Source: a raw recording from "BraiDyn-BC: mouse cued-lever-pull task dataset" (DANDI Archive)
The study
25 mice learned over 15 sessions to pull a lever with the right forelimb after a tone for water. The collection was made to relate cortex-wide activity to movement and to changes in behaviour during learning; mice were also filmed at rest.

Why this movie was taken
It is one resting recording among many, not chosen for its content. An awake, head-fixed, satiated female (VG1-GC#87, VGluT1-Cre::Ai162, 100 days old) was filmed after training day 7, without tones or rewards, lever free to pull. GCaMP6s in excitatory neurons reports population calcium, not single cells, through the intact skull. Olfactory bulbs are at top, visual cortex at bottom, left hemisphere on the left. Left panel: blue-excited fluorescence, fixed contrast. Right panel: blue minus violet dF/F against each pixel's 25th percentile in this clip, -7.7% (black) to +20.7% (white); some blood-flow signal may remain on vessels. The clip is a 59.4 s excerpt; each frame averages 9 raw frames (about 0.3 s), blurring faster events. Scale not recorded. Lever pulls: 1.4, 2.7-3.0, 8.1-8.3, 9.0-9.2, 11.5-11.9, 12.5, 13.8, 14.3, 16.9, 23.0-23.7, 29.7-30.0, 31.5, 39.8-40.4, 40.7, 43.0, 53.4-53.9, 54.5-54.8, 56.7, 57.1-57.3, 58.8 s. No licks detected.

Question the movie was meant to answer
How does activity vary across the dorsal cortex at rest, and does it relate to spontaneous lever pulls or body movement?

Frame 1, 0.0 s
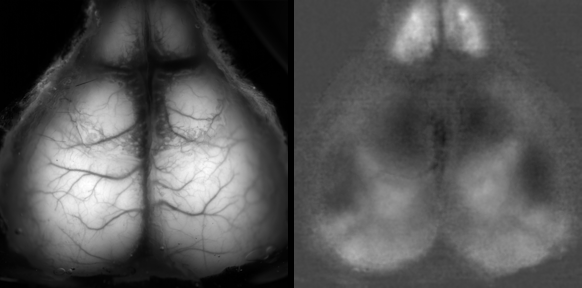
The dorsal cortex and olfactory bulbs of an awake mouse are seen here through the skull, with the frontal motor areas behind the bulbs, somatosensory cortex behind and lateral to them, and visual cortex at the back. When excitatory neurons fire, calcium enters and GCaMP6s brightens, so each patch sums the activity of many cell bodies, dendrites and axons. GCaMP6s decays over hundreds of milliseconds or more, so the signal trails the spiking. Thalamic input, callosal connections and neuromodulators that track arousal normally couple these areas, and in other mice spontaneous movements drive much of cortex. The clip asks whether resting activity here follows self-initiated pulls or body movement, with no cue or reward.

At this moment, before the first pull at 1.4 s, activity is divided by region. Both bulbs are far above their baseline, possibly driven by sniffing or odour, though breathing is not shown. Visual cortex and a wedge on each side, probably limb somatosensory cortex, are moderately raised, while medial frontal, probably motor, cortex and a lateral patch, probably barrel cortex, sit below theirs. A load sensor put body movement at 1.8 times the session average over these first 2 s, so limb and postural input may contribute. The pattern is nearly mirrored across the midline, which suggests shared input or callosal coupling. The dark streak along the midline follows the large sinus, so it may be residual blood signal.

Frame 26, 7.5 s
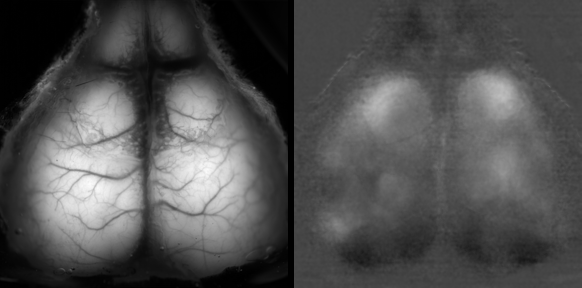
Cortical activity reversed around the first pulls, shifting from the back of the brain to the front. At 1.2 s, around the 1.4 s pull, frontal and lateral cortex fell to its lowest level of the interval while visual cortex stayed raised. By 2.4 s frontal motor and anterolateral, probably face and mouth sensorimotor, cortex was high on both sides, already before the 2.7 s pull.

During that pull, at 3.0 s, limb somatosensory cortex rose on both sides, about twice as strongly on the left, contralateral to the pulling forelimb. A compact left focus then lasted until about 4.8 s with the lever still. It lies posteromedially in the limb area, nearer where hindlimb than forelimb is usually mapped (PMC10097678), so postural or hindlimb input may contribute.

Frontal activity came in bouts: it fell to baseline at 3.3 and 4.5 s, was strong from 5.1 s, and spread backward only at 6.6-6.9 s. No pull occurred between 3.0 and 8.1 s, and the load sensor read 0.7-0.8 of the session average from 4 to 8 s, so large body movement is an unlikely driver; whisking, facial movement or internal dynamics remain possible. Visual cortex sank well below its baseline at 6.3 s, perhaps through reduced drive or local inhibition, and the bulbs fell early and stayed low. By 7.5 s frontal activity was waning, leaving uneven parietal and posterolateral patches.

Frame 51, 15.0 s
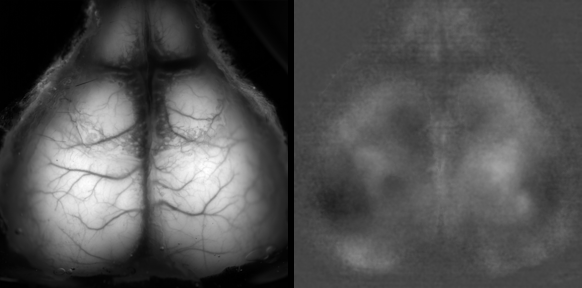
The cortex returned to the back-dominated pattern seen at the start, then switched again, so these look like recurring network states rather than one fixed response to a pull. As the 8.1-8.3 s pull began, medial frontal, probably motor, and barrel cortex became strongly active on both sides while limb somatosensory cortex stayed quieter. By 8.7 s the bulbs, limb somatosensory and visual cortex had risen, and limb cortex peaked at 9.3 s, around the 9.0-9.2 s pull. At 9.9 s they remained high while frontal cortex and part of barrel cortex fell below baseline. Body movement averaged 2.4 times the session mean from 8 to 10 s, so limb and postural feedback, with sniffing, could explain this; sniffing was not measured.

By 11.1-11.4 s most of the cortex had fallen, while the midline sinus brightened, perhaps a delayed blood response. The limb pattern returned at 11.7-12.0 s with the 11.5-11.9 s pull and outlasted the one at 12.5 s. Near the 13.8 s pull frontal, lateral and barrel cortex rose instead. Similar pulls thus accompanied different states.

By 15.0 s activity is weak and patchy, with left posterolateral cortex low. Limb activity was often stronger on the right, the side ipsilateral to the pulling limb, arguing against a simple right-forelimb signal.

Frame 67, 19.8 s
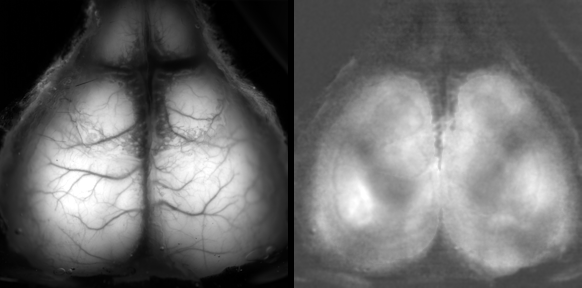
Nearly the whole dorsal cortex has become active together, about 3 s after the last pull, so this broad rise does not follow the lever. At 15.9 s activity was confined mostly to right parietal, probably limb somatosensory, cortex. That focus preceded the 16.9 s pull and outlasted it, and since it lies ipsilateral to the pulling limb, it more likely reflects left-limb or postural input. At 17.4 s the bulbs were bright and frontal cortex low, the back-dominated state seen around 9 s.

By 18.3 s the pattern had flipped: barrel and frontal cortex rose together as the left limb area fell below baseline. All but the midline faded at 18.6 s, with both limb areas now low. Frontal and barrel cortex returned at 18.9 s, a medial band reaching probable retrosplenial cortex joined by 19.2 s, and visual cortex strengthened by 19.8 s, with left barrel cortex strongest. The load sensor read 0.5 of the session average from 18 to 20 s, so the body was quiet as this built up; whisking, which the sensor need not detect, or internally generated activity fits better than postural movement. The bulbs stayed low, which argues against a field-wide lighting change.

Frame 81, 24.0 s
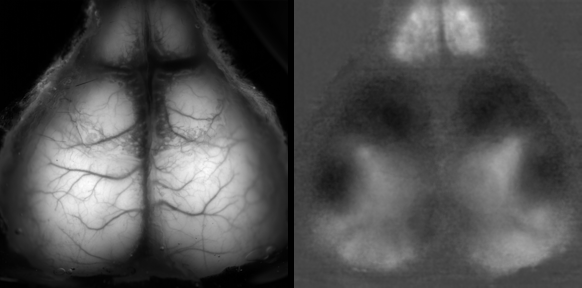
The cortex has swung from its broad active state back to the back-dominated one, and the switch began before the 23.0-23.7 s pull. Until 21.9 s, barrel cortex and a medial band from frontal to probable retrosplenial cortex stayed active, with a brief dip at 21.6 s, while the limb somatosensory area remained relatively quiet. No pull occurred between 16.9 and 23.0 s and the load sensor read 0.5 of the session average from 20 to 22 s, so this sustained activity belongs to a still body; whisking or internal cortical dynamics are possible drivers.

At 22.5 s the bulbs were already rising and the medial band had faded, leaving anterolateral frontal cortex active. During the pull, at 23.4 s, limb somatosensory and visual cortex rose on both sides, and body movement for 22-24 s averaged 1.8 times the session mean, so limb or postural feedback probably contributed to the former. By 24.0 s these were waning while frontal and barrel cortex had sunk below baseline, suggesting reduced firing, and the bulbs stayed high. Similar states accompanied pulls near 9 and 17 s, so some link to pulling is plausible, perhaps through shared posture or sniffing changes, though other pulls lacked this pattern.

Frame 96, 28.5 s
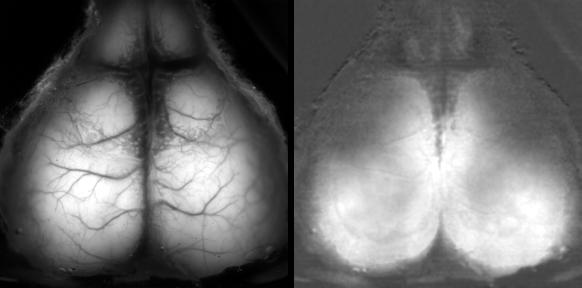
Retrosplenial, visual and parietal cortex have become strongly active together about a second before the next pull (29.7 s), with none since 23.7 s. This rise therefore isn't feedback from a recent lever pull, though preparation or other movement could contribute. At 24.6 s frontal and barrel cortex sank far below baseline, probably through reduced firing, as the bulbs' activity ended and a small limb somatosensory focus lingered, mainly on the left. Frontal and barrel cortex then recovered on both sides by 26.1-26.4 s. At 27.0 s anterolateral frontal cortex stayed high while limb and visual areas fell, and barrel activity strengthened again by 27.6 s.

By 28.5 s activity had shifted back and toward the midline, reaching medial frontal cortex and leaving anterolateral frontal cortex near baseline. Unlike the earlier back-dominated state, this one recruits probable retrosplenial cortex without strong bulb activity, suggesting a different network. The load sensor read 0.7 of the session average from 24 to 28 s, so the body was fairly still while activity moved through frontal and barrel cortex; the final shift falls in a 2 s average that also contains the coming pull, so its relation to movement cannot be told.

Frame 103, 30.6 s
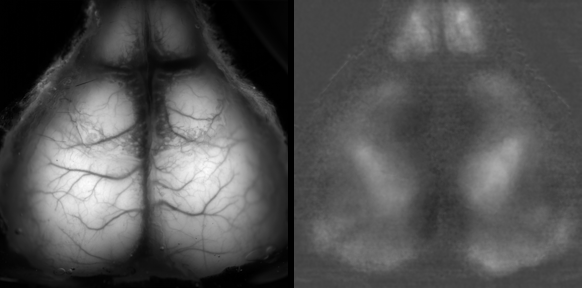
The cortex has narrowed from broad posterior-medial activity into the back-dominated state that accompanied earlier pulls, and the change began before the 29.7-30.0 s pull. Anterolateral frontal cortex dipped at 28.8 s, then barrel cortex and small medial frontal, probably motor, patches stood out on both sides at 29.1 s. By 29.4 s limb somatosensory cortex was emerging, more strongly on the right, as the bulbs rose.

At 30.0 s both limb areas were strongly active while barrel and anterolateral frontal cortex sank. This strengthens the link between this state and some pulls, but the early right-sided, ipsilateral onset suggests postural or left-limb movement starting before the lever moved, rather than a simple right-forelimb command.

By 30.6 s limb activity was fading and anterolateral frontal cortex had rebounded just above baseline, while medial frontal and retrosplenial cortex fell below theirs. The medial network thus probably stopped firing strongly around the pull, with GCaMP6s decay smoothing its decline.

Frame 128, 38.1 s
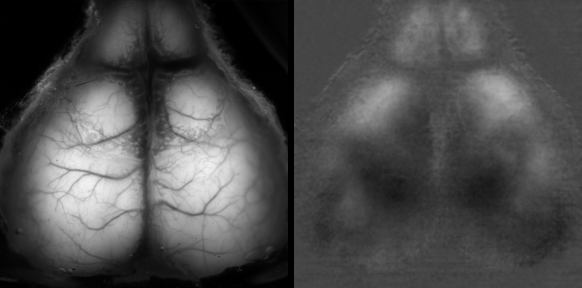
The cortex alternated between broad activation and deep quiet for several seconds with the lever still, so most of this swing was not tied to pulling. Just after the 31.5 s pull, at 31.8 s, excitatory activity was raised across both hemispheres. By 33.0 s it had collapsed, except mainly for a left probable barrel focus. It was widespread again from 33.6 s, sparing limb somatosensory cortex, and barrel cortex was strongest on both sides at 35.7 s; the bulbs sat below baseline until 35.4 s. The load sensor read 0.6 of the session average from 32 to 36 s, so these large activations arose while the body was quiet; whisking was not measured.

From 36.0 s the bulbs rose, and at 36.9 s frontal and anterolateral cortex fell far below baseline, probably because firing dropped sharply, though delayed blood flow may deepen the dip. Body movement averaged 1.5 times the session mean from 36 to 38 s without any pull, yet limb cortex did not rise. The bulb-high, frontal-low pattern can thus accompany movement without a pull, while the limb component seems tied more closely to pulling or to particular limb movements.

At 38.1 s anterolateral frontal cortex has rebounded on both sides while limb cortex stays low. The next pull is 1.7 s away, so preparation is possible, but similar rebounds occurred without an imminent pull.

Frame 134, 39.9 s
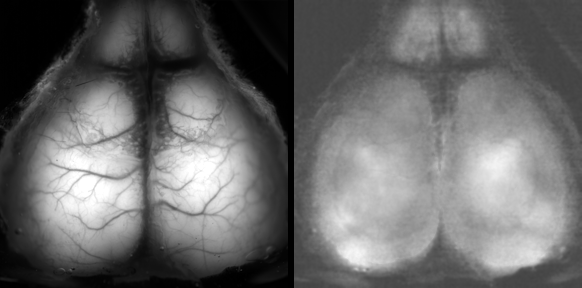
Limb somatosensory cortex has joined a nearly cortex-wide activation as the 39.8-40.4 s pull begins, with posterior visual cortex and the bulbs also strongly raised. The anterolateral frontal rebound had largely faded by 38.4 s, which weakens the idea that it was sustained preparation. Barrel and medial frontal, probably motor, cortex took over on both sides at 38.7-39.0 s, a second before the pull, and stayed active at 39.3 s while activity elsewhere dipped, so arousal, whisking or motor preparation could have recruited them. Visual and retrosplenial cortex then rose at 39.6 s, too close to the start of the pull for 0.3 s averages to say which came first.

Between 39.6 and 39.9 s, the limb area went from relatively quiet to among the most active regions, more strongly on the right. As near 30 s, this ipsilateral bias suggests left-limb or postural input alongside the pull. Unlike then, frontal and barrel cortex remain above baseline, so limb recruitment doesn't require their suppression, although a later drop is possible.

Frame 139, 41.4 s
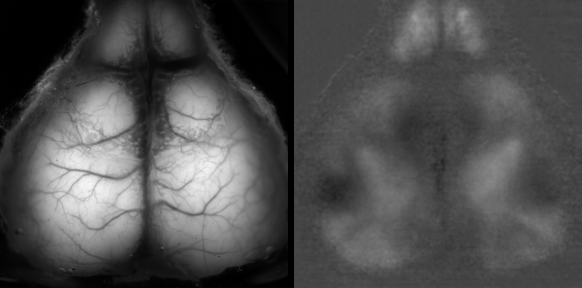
The cortex has completed the same sequence seen around the 30 s pull: limb somatosensory cortex activates, frontal and barrel cortex drop, then anterolateral frontal cortex rebounds. Limb cortex peaked on both sides by 40.2 s, during the pull, with visual cortex and the bulbs also high. By 40.5 s anterolateral frontal cortex had fallen below baseline on both sides, and part of barrel cortex had joined it by 40.8 s. The drop noted as possible at 39.9 s therefore came, only a few hundred milliseconds behind limb recruitment. Reduced thalamic drive or local inhibition could cause it, though residual blood signal may deepen it.

Limb activity was sustained through the brief 40.7 s pull without a separate peak; slow GCaMP6s may merge the two responses, and the blood-flow correction, large by now, may prolong them. It stayed stronger on the right, again suggesting left-limb or postural input. By 41.4 s limb and visual activity is fading, anterolateral frontal cortex has rebounded within about 0.3 s, and medial frontal and barrel cortex remain low. Body movement averaged 2.4 times the session mean from 40 to 42 s, among the highest values of the clip, so the repeat ties this sequence to pulls or to the body movements accompanying them, which cannot be separated here.

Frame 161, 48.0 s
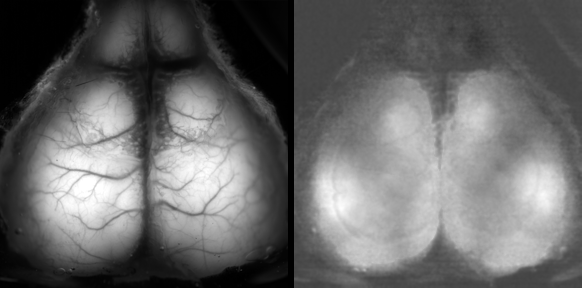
The cortex has moved from a brief limb response around the 43.0 s pull into one of its strongest global activations so far, 5 s after that pull and 5.4 s before the next. At 42.6 s, just before the pull, anterolateral frontal cortex was high on both sides while left limb and left visual cortex sat low. Limb somatosensory cortex peaked on both sides at 43.2 s within a broad activation, and by 43.5 s it stayed up while anterolateral frontal cortex was down, as near 30 and 40 s. This time barrel cortex was not suppressed and the bulbs stayed near baseline, so the limb-frontal exchange seems separable from bulb activity.

Anterolateral frontal cortex was active again at 44.1-44.4 s over a posterior trough, then barrel and medial frontal, probably motor, cortex led at 44.7 s. At 45.9 s anterior cortex stayed active while visual cortex sank far below baseline and parietal cortex more mildly, probably through reduced firing. They recovered by 46.8 s, and by 48.0 s both hemispheres are high, strongest in barrel cortex. The load sensor read 0.4-0.5 of the session average from 44 to 48 s, so this build-up belongs to one of the stillest stretches of the clip; whisking or internally generated activity could drive it. The quiet bulbs argue against a field-wide brightness change.

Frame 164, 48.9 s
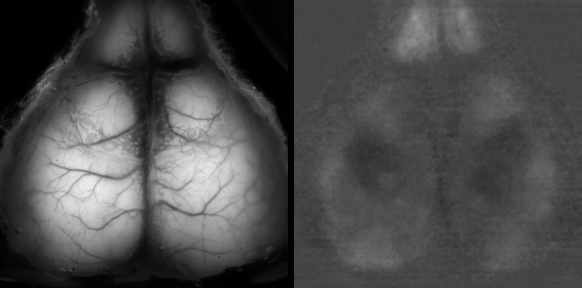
The cortex has shut down its global activation in under a second, from front to back, with no lever pull since 43.0 s. By 48.3 s barrel and medial frontal cortex were fading while visual cortex became relatively prominent and the bulbs began to rise. Limb somatosensory cortex, the quieter area at 48.0 s, briefly evened out with its neighbours, and a small focus brightened on the left.

At 48.6 s anterolateral frontal cortex had fallen below baseline while posterior cortex was still raised. By 48.9 s it has rebounded slightly above baseline on both sides, while limb cortex has sunk below. This echoes the frontal drop and rebound seen around the 30 and 40 s pulls, but with only weak limb recruitment, so that exchange doesn't require a pull.

Given slow GCaMP6s decay, excitatory firing probably stopped abruptly, through withdrawn thalamic or arousal drive, or inhibition. Rising bulbs could reflect a sniff, which was not measured, and argue against general dimming.

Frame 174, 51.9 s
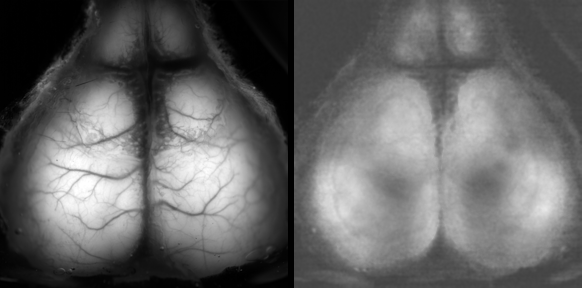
The cortex has gone through two cycles of activation, each starting from a trough, while the lever stayed still, so these swings can recur without pulling. By 49.5 s anterolateral frontal cortex was active on both sides while limb somatosensory and visual cortex fell far below baseline. Barrel and medial frontal, probably motor, cortex joined at 49.8 s, and activity was widespread by 50.4 s, including retrosplenial cortex. This resembles the front-to-back build-up before 48.0 s.

It faded to a frontal and barrel remnant at 51.0 s and dropped near or below baseline by 51.3 s, fast enough for GCaMP6s that residual blood or movement signal may contribute. By 51.9 s barrel, medial frontal and retrosplenial cortex are strongly active, with limb cortex relatively quiet.

The load sensor read 1.1 of the session average from 48 to 50 s but only 0.4 from 50 to 52 s, so the second cycle arose in a nearly motionless body. Slow rhythms of quiet wakefulness fit this; bouts of whisking, which the sensor need not detect, remain possible. The bulbs now rise with the cortex, so they aren't consistently opposed to global activation. The next pull is 1.5 s away, so preparation is possible but unproven.

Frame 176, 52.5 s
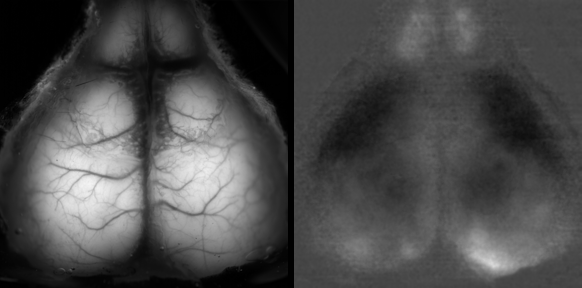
The cortex has again shut down from front to back, ending the global activation in about 0.6 s with the lever still. By 52.2 s anterolateral frontal, probably face and mouth sensorimotor, cortex had already lost its activity on both sides while medial frontal, barrel and retrosplenial cortex were only fading. By 52.5 s it has sunk far below baseline and the rest is mostly near baseline. This repeats the drop near 48.6 s, again without limb somatosensory recruitment. Withdrawn thalamic or arousal drive, or local inhibition, could stop the firing; residual blood signal may deepen the dip.

Posterior visual cortex behaves differently on the right: a focus there reached about 11% above baseline by 52.2 s and held that level at 52.5 s, while left visual cortex halved, from about 11% to 5%. Right visual neurons therefore probably kept firing as the rest of the cortex fell quiet. Visual input, an eye movement or spontaneous activity could cause this, but none was measured. The bulbs stay raised, arguing against general dimming. The next pull is 0.9 s away, so a preparatory link remains possible but unproven.

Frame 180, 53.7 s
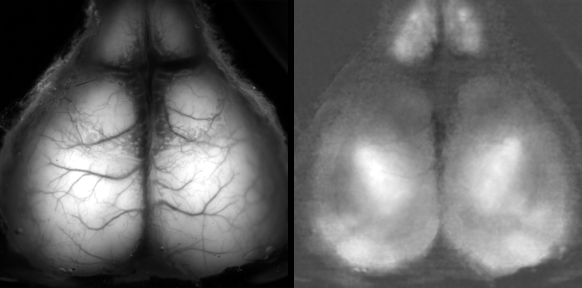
The cortex went from a deep trough to a near-global activation just before the 53.4 s pull, then concentrated its activity in limb somatosensory cortex as the lever moved. At 52.8 s the trough spread back from anterolateral frontal into limb and barrel cortex, while the right visual focus was fading. By 53.1 s excitatory activity had rebounded across both hemispheres, frontal cortex included. This preceded the pull, so preparation, arousal or earlier body movement could have driven it, but lever feedback could not.

Limb cortex rose above its neighbours on both sides by 53.4 s and is strongly active at 53.7 s, with the bulbs and visual cortex also high and frontal cortex down to near baseline. This order resembles the 40 s pull and again ties limb recruitment to pulling. This time the left limb area is at least as active as the right, so the earlier right-sided bias isn't fixed; right-forelimb feedback may contribute, alongside posture or the other limbs.

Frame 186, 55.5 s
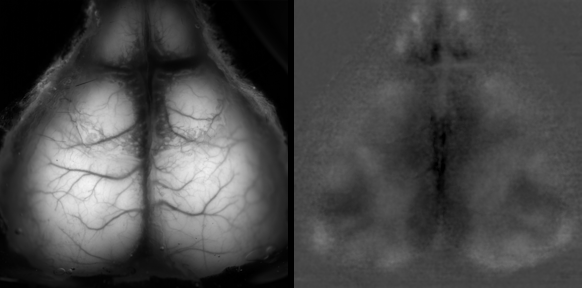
Limb somatosensory cortex responded twice, once around each of two closely spaced pulls, before the cortex went through the now familiar frontal drop and rebound. The first response held to 54.0 s, as posterior visual cortex peaked, then faded by 54.3 s with the lever at rest. Limb activity rose again during the 54.5-54.8 s pull and reached a second, weaker peak at 54.9 s. Unlike at 40.7 s, the responses are separate, which strengthens the tie to pulling or its accompanying body movement. Both hemispheres took part about equally, so feedback from the right forelimb alone is unlikely.

Medial frontal and barrel cortex were already dipping at 54.0-54.3 s, but the deep bilateral suppression came at 55.2 s, as limb activity waned. By 55.5 s anterolateral frontal cortex has rebounded slightly above baseline while medial frontal and retrosplenial cortex have sunk. Local inhibition or reduced thalamic drive could produce this; changes this fast in GCaMP6s may include residual blood or movement signal.

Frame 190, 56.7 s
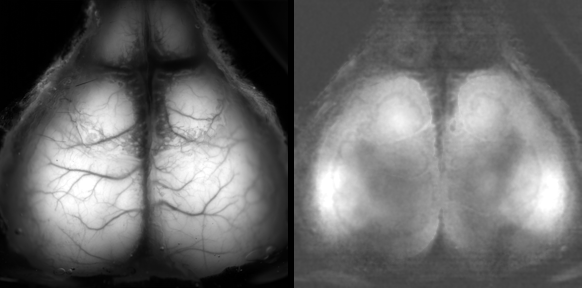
Excitatory activity collapsed across nearly the whole dorsal cortex, then rebounded in barrel and medial frontal, probably motor, cortex as the 56.7 s pull began. The anterolateral frontal rebound was gone by 55.8 s, and by 56.1 s both hemispheres were in the clip's deepest trough, at the floor of the display over about half the cortex. A shared drop in thalamic or arousal drive, or widespread inhibition, could cause this, with residual blood signal deepening it. The bulbs dipped below baseline too, so a smaller shared brightness change cannot be excluded. Body movement averaged 1.8 times the session mean from 54 to 56 s, so the collapse followed an active spell rather than rest.

By 56.4 s frontal and barrel cortex were recovering while limb somatosensory and visual cortex stayed far below baseline. At 56.7 s barrel cortex is strongest on both sides, with a left-biased frontal focus. Recovery began before the lever moved, so whisking, arousal or preparation could contribute, but feedback from this pull could not have started it. Limb cortex has risen yet remains quieter than its neighbours, unlike at 53.7 s, so its prominence isn't required at pull onset; a delayed response remains possible.

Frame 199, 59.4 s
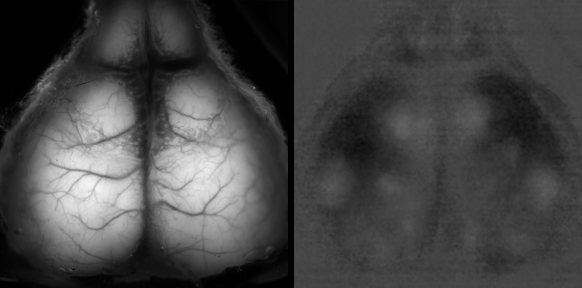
Limb somatosensory cortex responded within about half a second of the 56.7 s pull and peaked during the 57.1-57.3 s pull, so the two responses probably merge. It drew level with most of its neighbours by 57.0 s and dominated both hemispheres from 57.3 s to 57.6 s, when the bulbs and posterior visual cortex were also high. Frontal activity had meanwhile faded, and by 58.5 s anterolateral frontal cortex had risen again while barrel, medial frontal and retrosplenial cortex sank.

A compact left limb focus stood out at 58.5 s and strengthened around the 58.8 s pull, with a more diffuse right-sided rise of similar size. It lies contralateral to the pulling limb, but posteromedially, nearer where hindlimb than forelimb is usually mapped (PMC10097678), so it may report posture or the hindlimb rather than the pulling forelimb. Limb recruitment was weak compared with 57.3 s.

By 59.4 s anterolateral frontal cortex has dropped far below baseline, probably through reduced firing, leaving faint medial frontal and barrel patches. Across the clip, limb recruitment tracks many pulls and the spells of greater body movement around them, whereas the large broad activations often occur with the lever and body still (18-22, 34-36, 46-48 and 50-52 s), so gross movement does not drive them.

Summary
The dorsal cortex of this resting mouse switched repeatedly between bilateral network states, often within a second. GCaMP6s sums excitatory activity in each area; shared thalamic or arousal drive and callosal coupling probably keep the hemispheres similar.

One state joined active bulbs, limb somatosensory and visual cortex to quiet frontal and barrel cortex (0.0, 9.9, 24.0, 30.0 s), mostly when the body moved more. Another activated much of the cortex, often with barrel and medial frontal cortex prominent and limb cortex relatively quiet (19.8, 35.7, 48.0, 51.9 s), mostly when the body was still. A third, at 28.5 s, was posterior-medial, with little bulb activity.

Near 30, 40 and 54-55 s, limb activation was followed by an anterolateral frontal drop and a brief rebound. Global activity collapsed from front to back at 48.3-48.9 and 52.2-52.5 s, and the deepest trough came at 56.1 s. The clip ends with anterolateral frontal cortex suppressed and weak barrel, medial frontal and left limb patches (59.4 s). Residual blood signal may deepen the troughs and prolong the limb responses.

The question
Largely answered for this clip, though not for cause. Resting activity clearly varies by region and moment: compare 24.0, 52.5 and 59.4 s. Limb somatosensory signal averaged about 4 percentage points above its clip mean in the second after pull onset, more than in any time-shifted control. Examples are 23.4, 30.0, 40.2, 43.2, 53.7, 54.9 and 57.3 s. It was mostly bilateral, with a right bias near 9-18 and 40 s and a left one at 3-5 s, so a right-forelimb command or feedback alone cannot explain it. In other mice limb somatosensory cortex was also generally the most informative area about upcoming lever pulls (PMC9671502).

Body movement was recorded by a load sensor in 2 s averages. Limb cortex relative to the rest of cortex (r about 0.8), the bulbs and visual cortex (both about 0.7) rose with it, anterolateral frontal cortex fell (about -0.55), and mean cortical activity did not follow it (0.1). Two other resting mice, and this mouse in a task clip, also showed limb and bulb signals rising with movement and at least part of frontal cortex flat or falling.

The link is inconsistent: frontal and lateral cortex rose instead near 13.8 s, the 31.5 s pull brought little limb response, and large activations came without pulls in a still body (19.8, 35.7, 48.0 s). Pulls and body movement coincided, so their contributions cannot be fully separated, and 2 s averages cannot say which came first. Whisking, face and pupil remain unmeasured.

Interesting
Anterolateral frontal cortex dropped, then rebounded within about 0.3-0.9 s, after limb recruitment (30.0-30.6, 40.5-41.4, 55.2-55.5 s), but also with little limb recruitment at 48.6-48.9 s. The first rebound often lasted only one 0.3 s frame before another dip. This could reflect inhibition followed by rebound, perhaps in face or mouth cortex. I am fairly sure of the drop, less of the rebound, and unsure of the mechanism. Test with unaveraged frames, violet-channel checks, face video and interneuron recording or silencing.

The bulbs and limb cortex separated at 36.9 s, when body movement was high without a pull: the bulbs rose and limb cortex did not. In the 13 pull-free intervals the bulbs followed movement (r about 0.6) but limb cortex did not. Bulb activity may track sniffing during any movement, while limb cortex may need particular limb actions. Confidence is moderate for the separation, low for the cause. Record breathing and each limb, and block nasal airflow.

Large activations in a still body suggest whisking or internally generated cortical activity rather than gross movement. Confidence in the stillness is high, in the cause low. Test with whisker and pupil video.

Right posterior visual cortex held its activity at 52.5 s as the remaining cortex quietened. It could be visual input, an eye movement or a local spontaneous event. The asymmetry is clear but single, so confidence in meaning is low. Test with eye tracking, darkness and longer recordings.

